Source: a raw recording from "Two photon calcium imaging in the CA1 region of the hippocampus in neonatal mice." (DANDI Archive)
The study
The authors image CA1 in unanaesthetised, head-fixed mouse pups 5 to 12 days old, in most sessions recording spontaneous movements too, to ask how pyramidal cell and interneuron activity relates to the pup's own movements and whether this changes with age.

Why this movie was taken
It is one of many sessions across ages, not chosen for its content, so it may be uneventful. GAD-Cre pup, postnatal day 9, spontaneous activity, no stimulus; upper part of the pyramidal cell layer. Single grey panel: virally expressed GCaMP6s in pyramidal cells and interneurons, brighter when calcium rises. The tdTomato channel marking interneurons is not shown, so cell types cannot be told apart by label. The clip is 59.4 s, 169 frames, about 0.35 s apart, each averaging 3 raw frames (9065-9571 of 12500), which blurs fast events. Nominally 1 µm per pixel. Fixed contrast, gamma 0.8, light smoothing; motion-corrected by the authors, but movements can still shift the focal plane; bleaching is uncorrected. Recorded events: complex movements at 0.0, 12.8-14.1, 20.1-21.4, 25.6-27.3, 32.8-34.5, 42.6 and 47.9-49.2 s; twitch at 7.8 s; startle at 58.2 s.

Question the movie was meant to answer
Which cells change in brightness, when, and does this bear any relation in time to the pup's movements?

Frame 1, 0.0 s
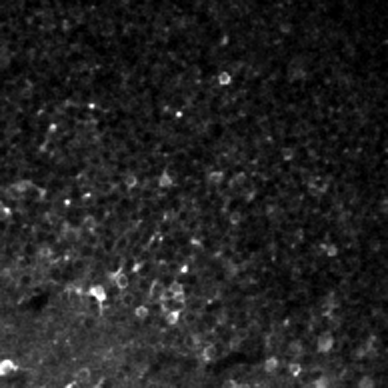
This is the upper CA1 pyramidal layer of a nine-day-old pup, where densely packed pyramidal cells fire under the control of scattered GABAergic interneurons. Action potentials open voltage-gated calcium channels, and GCaMP6s reports the calcium with a decay of around a second or more, so brightening marks recent firing, probably bursts, rather than single spikes. In young pups, twitches and other movements send sensory feedback that reaches the hippocampus and can recruit CA1. Around this age, perisomatic inhibition is strengthening, and work in pups suggests that the response to movement shifts from recruitment toward suppression. The recording asks which response, if any, appears here.

Most cells seem quiet or weakly expressing: many somata are only dark, rounded gaps in dim neuropil. Several cells form rings because the indicator fills the cytoplasm but is largely excluded from the nucleus. A few are bright throughout, including one with thick processes beside the ring cells, and small bright spots are probably dendrites or axons in cross-section. The bright, branched cell could be an interneuron, but shape alone cannot settle that. A complex movement is logged at this moment, yet one frame cannot separate active calcium from high resting calcium or strong expression, so this is only the reference state.

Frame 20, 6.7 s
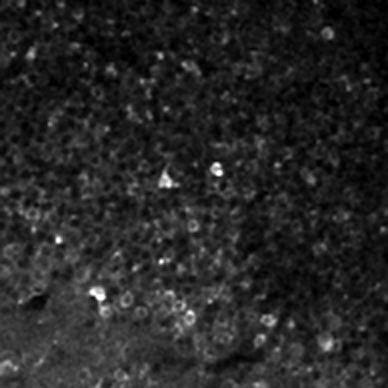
Individual neurons are firing at different times rather than the layer switching on together. The clearest is the cell touching the steadily bright, branched one: a faint ring at 1.1 s, it is brilliant by 2.1 s, then fades back to a ring by 6.7 s. A rise within about a second and a decay over several is what a burst of spikes looks like through GCaMP6s, as calcium enters quickly and is then cleared. Its bright neighbour hardly changes, which argues against a focal shift and suggests that neighbour has strong expression or sustained high calcium.

Many compact spots that were bright as the pup moved at 0.0 s, probably dendrites or axons, fade smoothly to a low level by about 4 s, as if they had been loaded with calcium around that movement and were now clearing it. Other ring cells come up later, including a close pair at 6.7 s, and the triangular cell brightens more gradually from 3.5 s.

The ring cell's burst starts 1–2 s after the movement, so delayed recruitment is possible, but one coincidence proves little. The pair lights before the 7.8 s twitch, with no movement logged just beforehand.

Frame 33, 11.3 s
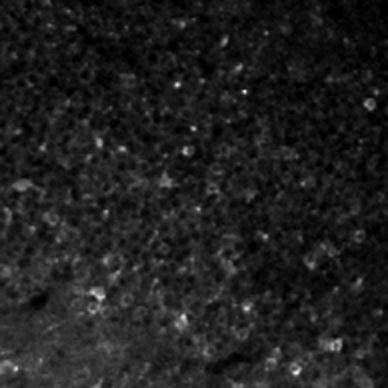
The layer now shows a loosely shared burst of activity, followed by a quieter spell with a few isolated cells firing. A teardrop-shaped cell near the bright, branched one, and a cluster of ring cells deeper in the field, brighten by 7.4 s. By 8.1 s many more somata and the neuropil between them have joined, so pyramidal cells probably received common input. Most have dimmed by 9.2–9.9 s, as calcium clears.

The layer is already climbing before 7.4 s, steps up around the 7.8 s twitch and peaks at about 8.1 s. Ongoing network activity, or a drive shared by muscle and hippocampus, fits the early rise, while feedback could add the last step. A few compact spots that were bright during the movement at 0.0 s also rise modestly, peaking near 8.5 s. The triangular cell stays in place throughout, so a large focal shift is unlikely, though a small one is possible.

That cell then fades, and the branched cell dims too by 11.3 s, so some of its earlier brightness was probably calcium rather than expression alone. Single cells still light at 10.6 and 11.3 s, with no movement logged just before.

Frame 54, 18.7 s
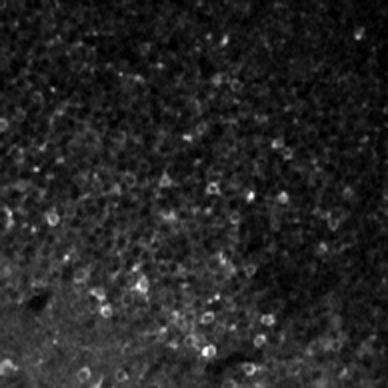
CA1 produces two more shared bursts, separated by a quiet spell, and only the first coincides with a movement. A pair of cells and many puncta are already bright at 12.7 s, at the edge of the 12.8 s movement, and more somata join by 13.8 s, so sensory feedback could be amplifying activity that had begun. Several compact spots, probably dendrites or axons in cross-section, light abruptly at 13.1–13.4 s, including ones that were bright at the movement at 0.0 s, then fade to half in about 1.4 s. That repetition suggests input tied to movement, although the tissue also shifts briefly at 13.1 s. One ring cell that is brilliant at 13.8 s stays bright at 14.8 s and is faint by 16.3 s, as expected while calcium is cleared.

At 17.7 s the layer is nearly silent apart from a few cells, including the one touching the irregular bright soma, which flares again as it did near 2 s. By 18.7 s ring cells light widely, about 1.4 s before the next logged movement and over 4 s after the last, so this burst is probably generated within the network or driven by shared input. The 13.8 s ring cell does not take part, so membership changes.

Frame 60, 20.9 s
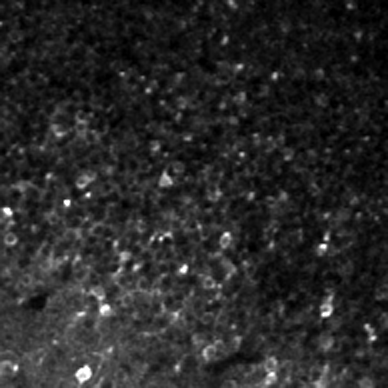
The burst that began before the movement peaks near 19.4 s, and a separate, sparser set of structures is then recruited as the pup moves from 20.1 s. The ring cell touching the irregular, dimmer soma flares again by 19.1 s, stays brilliant for about a second and begins to fade by 20.5 s, probably because repeated spikes held its calcium up. Many cells of the earlier group dim meanwhile.

An oval ring cell is only faint at 19.8 s but bright at 20.2 s, at movement onset. Two cells far apart flare by 20.5 s, and a row of puncta by 20.9 s. Several compact spots that lit during the movements at 0.0 and 12.8 s, probably dendrites or axons, were mostly faint at 19.8 s and are now brilliant again. Their return at a third movement makes chance unlikely and points to input tied to movement, through sensory feedback or a drive shared with motor circuits. No layer-wide surge accompanies them, so movement here recruits a select few.

The tissue shifts slightly at 20.5 s, which may add some outlines, but the triangular cell holds its place.

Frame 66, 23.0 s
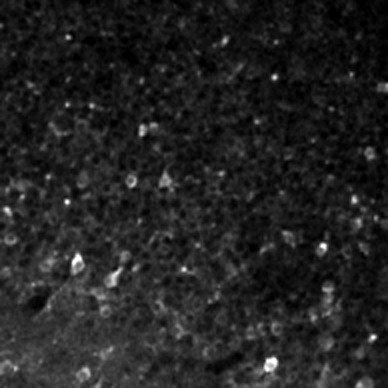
As the pup stops moving (21.4 s), the wider activity in CA1 subsides and a few neurons, probably firing bursts, stand out. The bright cell beyond the dark gap, probably a vessel, dims steadily from 20.9 s, and many somata and the neuropil fade, as expected when calcium is cleared faster than new spikes bring it in.

A teardrop-shaped cell, only faint at 21.9 s, is brilliant by 22.3 s, along with a thin process running from its soma toward that gap. Spikes spreading into a dendrite or axon would load both with calcium. A second cell with a thick process starts to rise at 21.9 s, and a ring cell near the triangular one follows at 22.3–22.6 s. Their shapes do not settle whether they are interneurons.

These onsets come 0.5–1 s after movement ends, so delayed feedback, release from inhibition or ongoing network activity could each explain them. The triangular cell stays in place, making a large focal shift unlikely.

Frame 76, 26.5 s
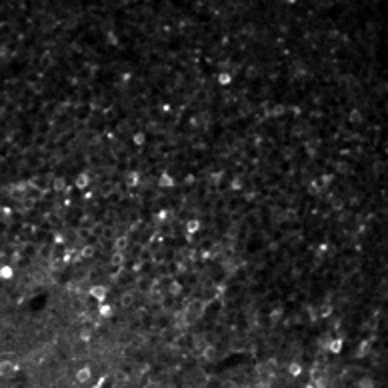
CA1 goes from a quieter spell with a few cells firing to a broader activation as the pup begins moving at 25.6 s. The teardrop cell and its thick-process neighbour fade through 24.8 s as calcium is cleared, while a cell below the irregular soma appears at 24.0 s, peaks near 24.8 s and fades, well clear of any logged movement.

By 25.5 s, at the edge of movement onset, two cells are already brilliant: the ring cell touching the irregular soma and one far to its side. GCaMP6s takes time to rise, so their spiking probably began before sensory feedback could arrive. By contrast, compact spots that lit with the movements at 12.8 and 20.1 s are faint at 25.5 s and bright again by 26.2–26.5 s, this time with many ring cells. The repeated, abrupt rise just after onset fits movement-related input added to ongoing activity. The ring cell below the triangular one, brilliant at 13.8 s, also flares again.

Some of the change may be a small focal shift: the teardrop cell's remaining outline vanishes after 25.8 s while new outlines appear around it.

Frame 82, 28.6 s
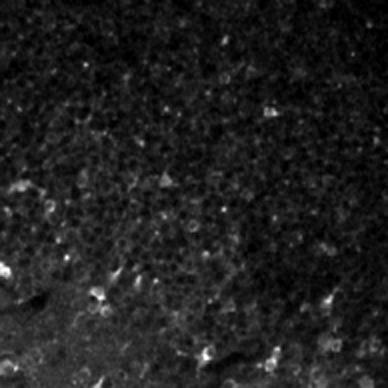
As the movement ends at 27.3 s, firing in CA1 subsides. The ring cell below the triangular one and the ring cell far above it keep their outlines while dimming from about 27.2 s to faint rings by 28.6 s. The compact spots that lit with the movement fade smoothly over the same time, falling to half about 1.4 s after their peak, and the neuropil fades too. Gradual loss with steady outlines is what calcium being cleared faster than spikes renew it would produce.

Some of the change of cells is probably tissue movement instead. Between 27.2 and 27.6 s a slanting process, a ring cell beside the bright pair and a wavy neurite appear together, as the tissue's fine texture settles after the movement. So many simultaneous changes suggest that the focal plane moved back, though some of these structures may also be active. The teardrop cell that fired after the previous movement stays dark this time.

A compact pair elsewhere lights at 26.9 s, still during movement; activity and shift remain possible there.

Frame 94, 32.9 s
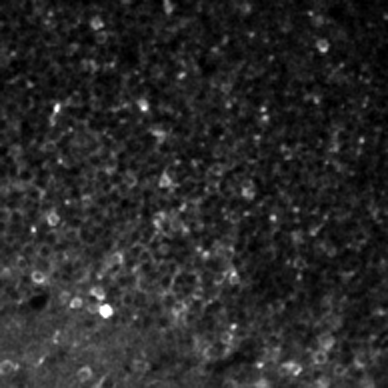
CA1 passes from quiet, lowest near 29.0 s, into a build-up of firing that starts before the pup moves at 32.8 s. A curved ring cell beside the slanting process comes up from 29.3 s and is clear by 30.4–30.8 s. A round cell below the triangular one is brilliant at 30.1 s and faint by 31.5 s, as expected when a brief burst loads the cell with calcium that is then cleared. A ring cell level with the triangular one, beside some puncta, follows at 30.8 s, then scattered ring cells at 31.5 s. By 32.2 s the ring cell touching the irregular soma has flared, as at 25.5 s, again just before movement.

Sensory feedback from this movement cannot explain onsets up to 3 s earlier; ongoing network activity, or drive shared with motor circuits, could. The same ring cell also flared near 2 and 17.7 s with no movement following soon, so it is not a reliable predictor.

Between 32.5 and 32.9 s the fine texture of the layer begins to change, so the cells that appear at 32.9 s may partly reflect focal shift.

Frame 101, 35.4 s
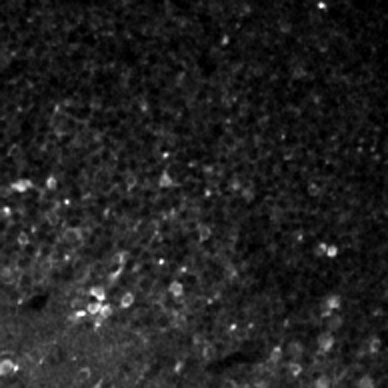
Firing in CA1 broadens sharply during the movement, peaks near 33.6 s and subsides while the pup is still moving. The ring cell touching the irregular soma, active before the movement, fades from 32.9 s as its calcium is cleared. Others rise later: the ring cell above it brightens at 33.2 s and flares by 33.6 s, joined by an oval ring cell beside the bright pair and a round one below the triangular cell. The compact spots that lit with the earlier movements are faint at 32.9 s and brilliant by 33.2–33.6 s. In younger rat pups a somatosensory stimulus excites CA1 after about 0.2 s [PMC10217913], so onsets 0.4–0.8 s into the movement could be sensory feedback, here recruiting a recurring set on top of ongoing activity.

The tissue's fine texture also changes at 32.9–33.6 s, so focal shift may have brought some outlines into view. The spots' smooth fading from 33.9 s, to half in about 1.4 s while the triangular cell holds its shape, still indicates falling calcium.

After movement ends at 34.5 s, the neuropil dims, yet a ring cell between the bright pair strengthens by 35.4 s, so a few cells probably keep firing.

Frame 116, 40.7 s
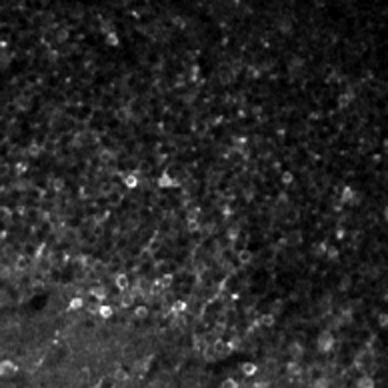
CA1 falls quiet after the movement, then builds a broad, changing burst of firing with no movement logged from 34.5 to 42.6 s. Most somata dim until about 36.4 s as calcium is cleared; by 37.1 s two cells flanking the elongated dark gap have lit up. By 38.2 s many ring cells and the neuropil have brightened, 3.7 s after movement ended and over 4 s before the next. Sensory feedback is therefore unlikely to have started this, and network activity or shared input fits better. The compact spots that had lit with each movement rise only weakly, near 37.8 s, so this burst engages a largely different set.

Different cells join in turn. A ring cell with a straight process is brilliant at 38.2 s and nearly gone by 40.7 s; the process looks like a pyramidal cell's apical dendrite, though an interneuron is possible. The ring cell touching the irregular soma flares again by 38.9 s, far from any movement, and stays bright, probably through repeated spiking. One beside the triangular cell is brilliant at 40.7 s.

The triangular cell blurs at 38.9 s and sharpens again, so a slight focal shift may explain some turnover, including the wavy neurite at 40.7 s.

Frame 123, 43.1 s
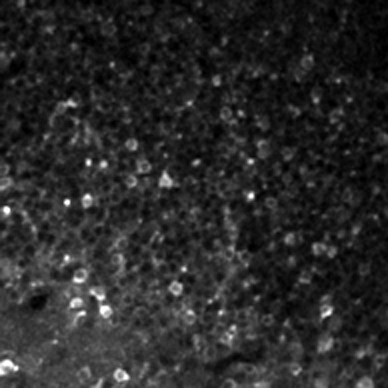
CA1's ongoing burst passes to new cells before the brief movement at 42.6 s, and a distinct, familiar set joins just after it. The ring cell beside the triangular one fades from 41.0 s as its calcium is cleared. The cell touching the irregular soma, already bright from its 38.9 s flare, flares again at 41.4 s. Because it often brightens well away from movement, this is probably just frequent firing. A ring cell near the edge of the layer flares at 41.7 s, also too early for sensory feedback.

By 42.4 s several ring cells around the triangular one have appeared, and the layer's overall activity is close to its peak. An oval cell nearby goes from faint at 42.4 s to bright at 42.8 s. At 43.1 s several compact spots that lit with the earlier movements become bright together, with a round ring cell below the triangular one that also lit at 33.6 s. Here the tissue's fine texture hardly changes, so a focal shift does not explain them; calcium entering these structures in response to the movement, or to a drive shared with it, does.

A curved process appearing as the wavy neurite weakens could still reflect slight shift elsewhere.

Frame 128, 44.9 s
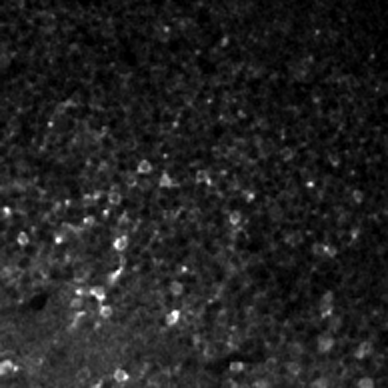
CA1's shared burst winds down after the brief movement at 42.6 s, while the structures recruited with that movement peak and then fade. The compact spots are strongest at 43.5 s, about 0.9 s after the movement, and have lost half their rise by about 44.6 s. The round cell below the triangular one follows the same course and is faint by 44.9 s, and the ring cell touching the irregular soma dims, as expected when calcium is cleared faster than spikes replace it.

Near the irregular soma, a short curved process lights by 43.5 s. An oval ring cell at its far end appears at 43.8 s, is brilliant by 44.2 s and begins to fade by 44.9 s. The process could be that cell's dendrite, but no clear join is visible, so it may belong to another neuron. Below the round cell, another soma flares abruptly at 44.5 s.

These later onsets come 0.9–1.9 s after movement, so delayed feedback is possible, but continuing network activity fits too. The layer's fine texture stays steady, so focal shift probably adds little, though several ring outlines do come and go together around 43.8–44.2 s.

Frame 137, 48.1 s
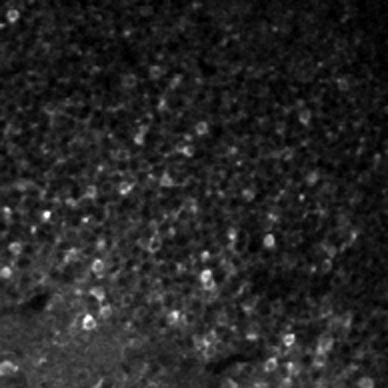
CA1 finishes one burst and builds another, with the new firing beginning before the pup moves at 47.9 s. The oval ring cell and its curved process fade together through 46.0 s, which weakly supports their belonging to one neuron. The soma that flared at 44.5 s stays bright and a close neighbour joins it by 46.0 s, while the layer around them is at its quietest.

A cell at the layer's edge is brilliant by 46.7 s. A stacked pair, faint then, strengthens through 47.4 s, when scattered ring cells also appear. Many more somata are bright at 47.7 s, including one below the irregular soma that was not visible at 47.4 s. All these onsets precede the logged movement, by 0.2–1.2 s, so sensory feedback from it cannot explain them; network activity or input shared with motor circuits could. The compact spots that lit with earlier movements are still mostly faint at 48.1 s, so this build-up is separate from their recruitment.

The triangular cell holds its place, but the pair changes shape, so slight focal shift may add to this spread.

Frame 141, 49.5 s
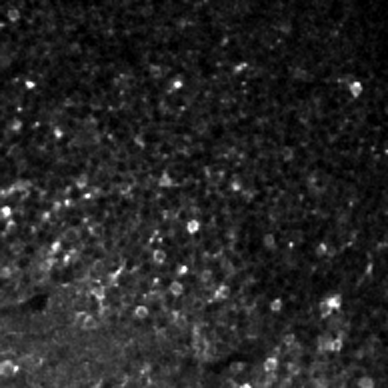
Movement (47.9–49.2 s) again recruits the recurring set of structures in CA1, while a brief tissue shift accounts for some of the other turnover. Compact spots that lit at each earlier movement, probably dendrites or axons in cross-section, are mostly faint at 48.1 s, bright at 48.4 s and strongest near 48.8 s. Two ring cells join them: a round one below the triangular cell, as at 33.6 and 43.5 s, and another brilliant by 49.1 s, as at 13.8 and 26.5 s. Such repetition fits input tied to movement, by sensory feedback or a drive shared with motor circuits.

The layer's fine texture changes most at 48.4 s, when the irregular soma's lower neighbour breaks from a ring into crescents and new outlines appear, so focal shift probably contributes to those. The spots do not vanish when the tissue settles but begin a smooth decline, which favours calcium.

The compact cell beyond the stacked pair keeps its outline while dimming through 49.5 s. Between 49.1 and 49.5 s a ring cell below the irregular soma's level and a distant cell brighten as movement ends, so delayed feedback or ongoing network activity could drive them.

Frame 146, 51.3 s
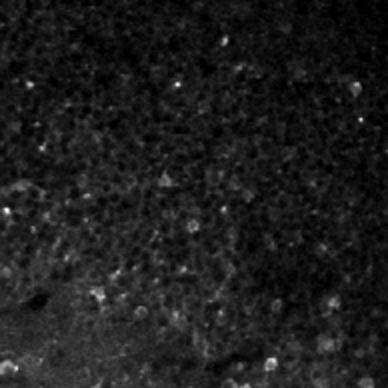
CA1 falls quiet after the movement that ended at 49.2 s, as most neurons stop firing or fire too little to replace the calcium they are clearing. The ring cell below the triangular one fades step by step from brilliant at 49.5 s to a faint ring at 51.3 s, and the irregular soma, the slanting process, many puncta and the neuropil dim with it. The spots that lit with the movement lose half their rise within about 1.4 s of their peak. Their outlines persist while the triangular cell hardly changes, so falling calcium explains this much better than a focal shift. The slanting process is bright here without the oval cell that lit with it at 44.2 s, so the two may belong to different neurons.

A few structures depart from the decline. A cell beside the elongated dark gap peaks at 49.9 s and still holds most of its brightness at 51.3 s, probably through continued spiking. Two compact spots, perhaps dendrites or axons, are clear by 50.6 s, 1.4 s after movement.

The layer also dimmed after the movements at 12.8, 20.1, 25.6, 32.8 and 42.6 s. Inhibition after movement could cause this, but so could a network burst running down.

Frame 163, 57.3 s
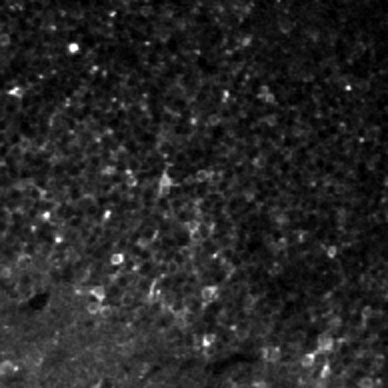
CA1 comes out of the lull and fires two overlapping bursts while the pup makes no logged movement. Activity is still low at 52.3 s, but by 53.4 s many ring cells, puncta and the neuropil have brightened, about 4 s after the last movement and nearly 5 s before the startle at 58.2 s. The layer peaks near 53.7 s, dips by 54.8 s and rises again by about 56 s. As at 38.2 s, network activity or shared input fits better than sensory feedback. The compact spots that brighten with movement stay low through both rises, so these bursts engage mainly other cells.

Firing passes between cells. The ring cell touching the irregular soma goes from faint to brilliant by 53.4 s, then fades to a faint ring by 56.2 s. This flare, far from movement, supports frequent firing over prediction of movement. The irregular soma peaks later, near 55.2 s, along with ring cells flanking the triangular cell. A ring cell above it brightens modestly at 52.7 s, fades, then is brilliant at 56.2 s, probably after a second, stronger spike burst.

These outlines hold still, supporting calcium changes. At 57.3 s the triangular cell lengthens and a curved process appears, so slight focal shift is possible there.

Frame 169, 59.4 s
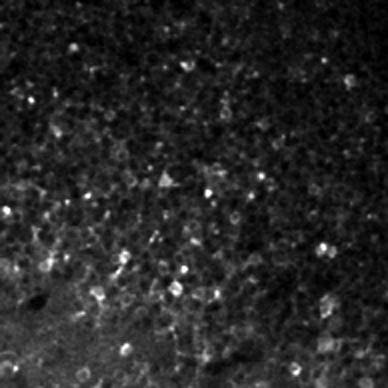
CA1's activity passes to new cells around the startle at 58.2 s, and the set that lit with every earlier movement is recruited again just after it. A cell in the smoother neuropil, away from the dense somata, is a faint ring at 58.0 s, brilliant at 58.3 s and dimming by 59.4 s. Another ring cell nearer the triangular one is already bright at 58.0 s, probably too early for sensory feedback.

The familiar compact spots, probably dendrites or axons, are faint at 58.3 s, bright by 58.7 s and still rising at 59.4 s. The round ring cell below the triangular one follows, faint at 58.7 s and brilliant by 59.4 s. The triangular cell shortens and the slanting process reappears at 59.4 s, so focal shift probably contributes to the last outlines, but not to the rise already under way at 58.7 s.

Across the minute, layer-wide bursts often begin before or far from movement, whereas this small set brightens within about half a second of every logged movement onset after the start and only modestly at the twitch. Network activity with consistent, selective recruitment at movement fits; no structure was consistently suppressed.

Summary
CA1 pyramidal cells excite and are restrained by local interneurons. Spikes admit calcium, which GCaMP6s reports as fast brightening and slower fading. Two kinds of activity overlap. Layer-wide bursts pass from cell to cell with changing membership, peaking near 8.1, 13.8, 19.4, 26.5, 33.6, 42.8 (after a plateau from 38.2), 48.8 and 53.7 s. They usually start building before movement or, at 36.8 and 52.7 s, far from it, so network activity or shared input probably starts them. Separately, a small fixed set of structures, mostly compact spots that are probably dendrites or axons plus a few somata, brightens at every complex movement and at the startle. It rises within about half a second of onset, peaks at roughly 0.6–1.2 s and loses half its rise in 1.1–1.4 s. Brief focal shifts at 13.1, 20.5, 26.2, 33.2, 48.4 and 59.4 s add some turnover.

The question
The movie answers it largely. Many scattered somata and the neuropil change brightness, but their link to movement is loose: bursts often precede it, although overall activity during movement is higher than expected by chance alignment in this minute. About nineteen compact structures are tightly linked, brightening at six or seven of the seven movements from 12.8 to 58.2 s. Many were also bright at 0.0 s, and as a group they rose only modestly at the 7.8 s twitch. Focal shift does not explain them: they fade smoothly, and at 42.6 s they brighten while the tissue stays still. This is consistent, selective recruitment, by sensory feedback or a drive shared with motor circuits; 0.35 s sampling cannot separate these. No structure is consistently suppressed. Without tdTomato, pyramidal cells and interneurons cannot be told apart.

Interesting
The movement-linked set could be interneuron dendrites and axons, or a pyramidal subset favoured by sensory input. Confidence is high for its recurrence, low for its identity. Another recording from this pup, with mostly startles, shows a much weaker effect, so movement type or imaging plane may matter. The tdTomato channel and whole-session averages by movement type would test this.

Layer-wide bursts recur roughly every 5–7 s, with one longer gap. A slow network rhythm might make movement more likely or share its drive, since activity tends to climb before movement and fall 1–2 s after. Confidence is low to moderate from one minute. Compare population traces with time-shifted movements across sessions. The fall could be inhibition or a burst running down; silencing interneurons would help separate these.

The ring cell touching the irregular soma flares about eight times (1.8, 17.5, 19.1, 25.5, 32.0, 38.9, 41.4, 53.4 s), never within the second after a logged movement begins. It may simply fire often, or be an unusually connected hub. Confidence is high for the flares, low for the cause. Stimulating that cell alone would test it.

